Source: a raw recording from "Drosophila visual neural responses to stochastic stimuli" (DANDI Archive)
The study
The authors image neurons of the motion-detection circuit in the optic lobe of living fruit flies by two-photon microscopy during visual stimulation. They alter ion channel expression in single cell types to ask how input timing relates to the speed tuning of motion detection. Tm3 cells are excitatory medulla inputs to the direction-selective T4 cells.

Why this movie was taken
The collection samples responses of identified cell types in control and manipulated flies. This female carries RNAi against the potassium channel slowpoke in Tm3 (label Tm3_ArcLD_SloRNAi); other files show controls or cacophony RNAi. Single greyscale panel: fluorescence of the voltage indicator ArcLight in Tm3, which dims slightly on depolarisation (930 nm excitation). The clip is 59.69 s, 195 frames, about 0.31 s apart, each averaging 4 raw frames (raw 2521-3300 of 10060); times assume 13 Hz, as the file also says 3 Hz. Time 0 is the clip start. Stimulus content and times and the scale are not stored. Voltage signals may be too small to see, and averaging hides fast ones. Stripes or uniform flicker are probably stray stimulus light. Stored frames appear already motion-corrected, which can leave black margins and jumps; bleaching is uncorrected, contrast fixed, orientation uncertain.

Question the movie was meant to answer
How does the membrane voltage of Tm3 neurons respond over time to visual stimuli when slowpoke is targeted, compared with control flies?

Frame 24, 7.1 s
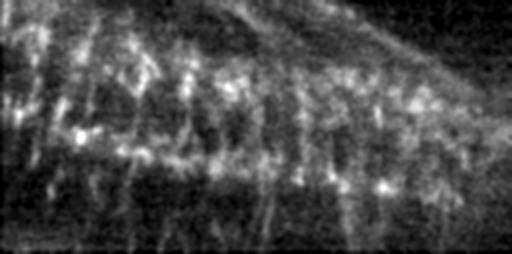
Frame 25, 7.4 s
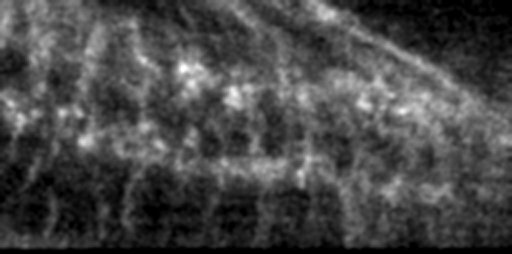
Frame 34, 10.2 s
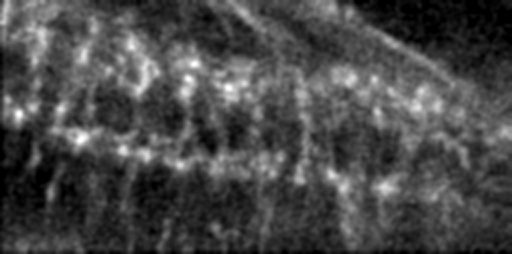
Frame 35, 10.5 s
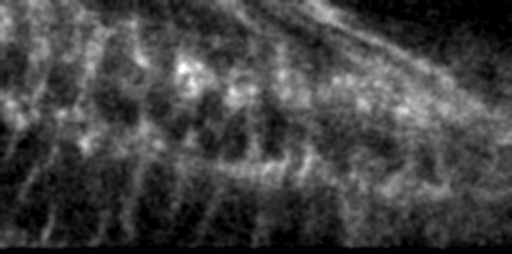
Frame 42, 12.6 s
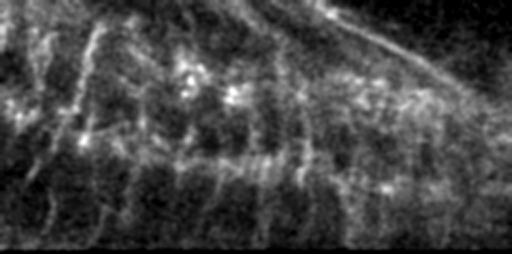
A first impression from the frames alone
Tm3 arbors dim together once about every ten seconds, probably a visually driven depolarisation. Frames: six dips near 3.1, 13.2, 23.1, 32.3, 43.1 and 53.2 s, averaging about 7% in the upper band and 6% in the lower, each lasting one to two seconds with outlines unchanged. Established: ArcLight dims on depolarisation. Inference: a repeating stimulus depolarises many Tm3 cells at once. The raw recording can therefore be aligned to this rhythm even though the file holds no stimulus times. A common light-path change is argued against by the unequal dip size but is not excluded.

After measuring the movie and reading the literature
Neurons dim whenever the flickering stimulus turns steady
In one fly, voltage-sensor light from many Tm3 visual neurons fell together by about 5% in all six ten-second cycles, at the moment when stray stimulus light changed from irregular flicker to a steady pattern, so the dimming is very probably stimulus-timed, though a voltage cause is untested.

The tests that would settle a voltage cause could not be run: there is no voltage-insensitive marker, stimulus log or access to the remaining raw frames. The dimming also failed to appear in the one usable control and the one cacophony-RNAi movie.

Within this one slowpoke-RNAi movie, Tm3 ArcLight fluorescence fell in 6 of 6 ten-second cycles. The rhythm survives motion screening (10.03 s) and registration (9.95 s), although the lower band alone is not significant. Bright arbors lose 6.7 +/- 0.8% in the trough frame, but only 2.3-4.3% relative to the preceding flicker. The event is a sawtooth: a one-second trough, then a five-second climb.

The clip contains its own stimulus clock. Fine stripes for about five seconds alternate with irregular light flicker in dark pixels, more strongly than in any of 1000 surrogates after correction for phase choice. Troughs coincide with the flicker-to-stripe switch. Two movies starting at raw frame 1 have nearly the same cycle phase, though one estimate is weak; two others differ by about one second. A programmed stimulus is well supported. That it alternates stochastic flicker with steady grey is inference.

Loss scales with brightness, so missing stray light explains little. All six row bands reach their minimum together, which argues against aliasing by scanning or four-frame averaging. The right side dims more than the left at matched brightness (p=0.004), against a uniform gain change. A tilt could produce that gradient, and the dip map correlates weakly (0.28) with true jump frames. Similarity and position are otherwise stable. ArcLight dims on depolarisation, and electrode recordings show that Tm3 voltage rises with luminance (PMC8891015). A shared depolarisation is the likeliest cause, about 62%; pH, tilt and gain remain open.

Dimming is not clearly repeated in any of five other movies. Two slowpoke flies offer one measurable cycle each (-4.0 and -3.7%, on rising baselines). The cacophony and control movies average +1.3 and +0.1%, although an injected copy of the dip was detectable in both. Genotype, depth and stimulus segment cannot be separated with one usable movie each.

The nearest paper opened, PMC8891015, already shows Tm3 voltage responding to stochastic light; only the slow change at epoch switches is left as new. The source paper could not be opened. A visual neuron responding to a visual stimulus is ordinary. The practical gain is that stray light recovers stimulus epochs where no times were stored. Folding all raw frames by stripe phase in control and slowpoke flies is the decisive check.

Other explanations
1. Additive stray-light step (about 3%): the corner changes by about -7 counts (-2.3 +/- 1.7%), bright arbors by 50-79. Corner subtraction leaves -8.2 +/- 0.8%. The small corner fall goes in the same direction, and may be scattered fluorescence.

2. Stimulus-locked detector gain or laser change (about 7%): multiplicative, so not excluded by scaling. Against it, brightness-matched strips dim unequally: left about -3.3%, right -5.9%, paired p=0.004; in the same rows p=0.002, right deeper in 6 of 6. With a shorter window the sixth cycle was equal (-5.0, -5.0).

3. Stimulus-locked depth change, tilt or fly movement (about 10%): 96% of pixels fall versus 38% in jump frames, but the dip map does correlate with the jump map (0.28; residual 0.22), and the left-right gradient that argues against gain would also fit a tilt.

4. Non-voltage fluorescence change such as pH, since ArcLight contains a pH-sensitive fluorophore (search abstract) (about 15%): could explain the slow ramp; untested. Bleaching alone cannot reverse every cycle.

5. Aliasing of fast flicker by scanning and four-frame averaging (about 2%): would shift the trough time with row; all six row bands have their minimum in the same frame.

6. Spontaneous rhythm (under 2%): does not predict coincidence with stray light.

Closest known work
PMC8891015 (opened at keyword passages) is the nearest paper opened: whole-cell recordings under 60 Hz binary white noise, Tm3 membrane potential positively correlated with luminance. Same: Tm3, voltage, stochastic light. Differs: electrodes, no slowpoke RNAi, no shared slow change at flicker-to-steady switches in the passages read. What is left as new is only the epoch-switch dimming in one slowpoke-RNAi movie.

PMC11450186 (opened at keyword passages): luminance gain control by Tm neurons; no Tm3 hit among the passages returned.

PMC9474608: source, could not be opened.

Seen only as search hits, not opened: PMC8371135, PMC4429559, PMC13211874. Two remembered leads, on contrast adaptation and optical voltage imaging in this circuit, could not be opened under the ids tried, so prior reports of this kind are not excluded.

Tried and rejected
Frozen-noise test: dark-pixel flicker does not repeat between cycles (correlations -0.47 to 0.41) or between two flies after 37 s (0.11). Stray light as a proxy for response: bright and corner signals are nearly uncorrelated in the flicker half (0.08). The large early dimming and partial recovery in the two movies starting at raw frame 1 (1515 to 1170 then 1325; 750 to 607 then 725) is mixed with bleaching, motion and a different opening flicker; not used as a replicate. Random-phase dip tests gave p=0.05 (2270), 0.11 (3299), 0.91 (2187) and 0.66 (3132). Stripe and flicker p values in a check were not corrected for choosing the phase; a check replaces them. Control 3064 has 104 usable frames and lost margins.

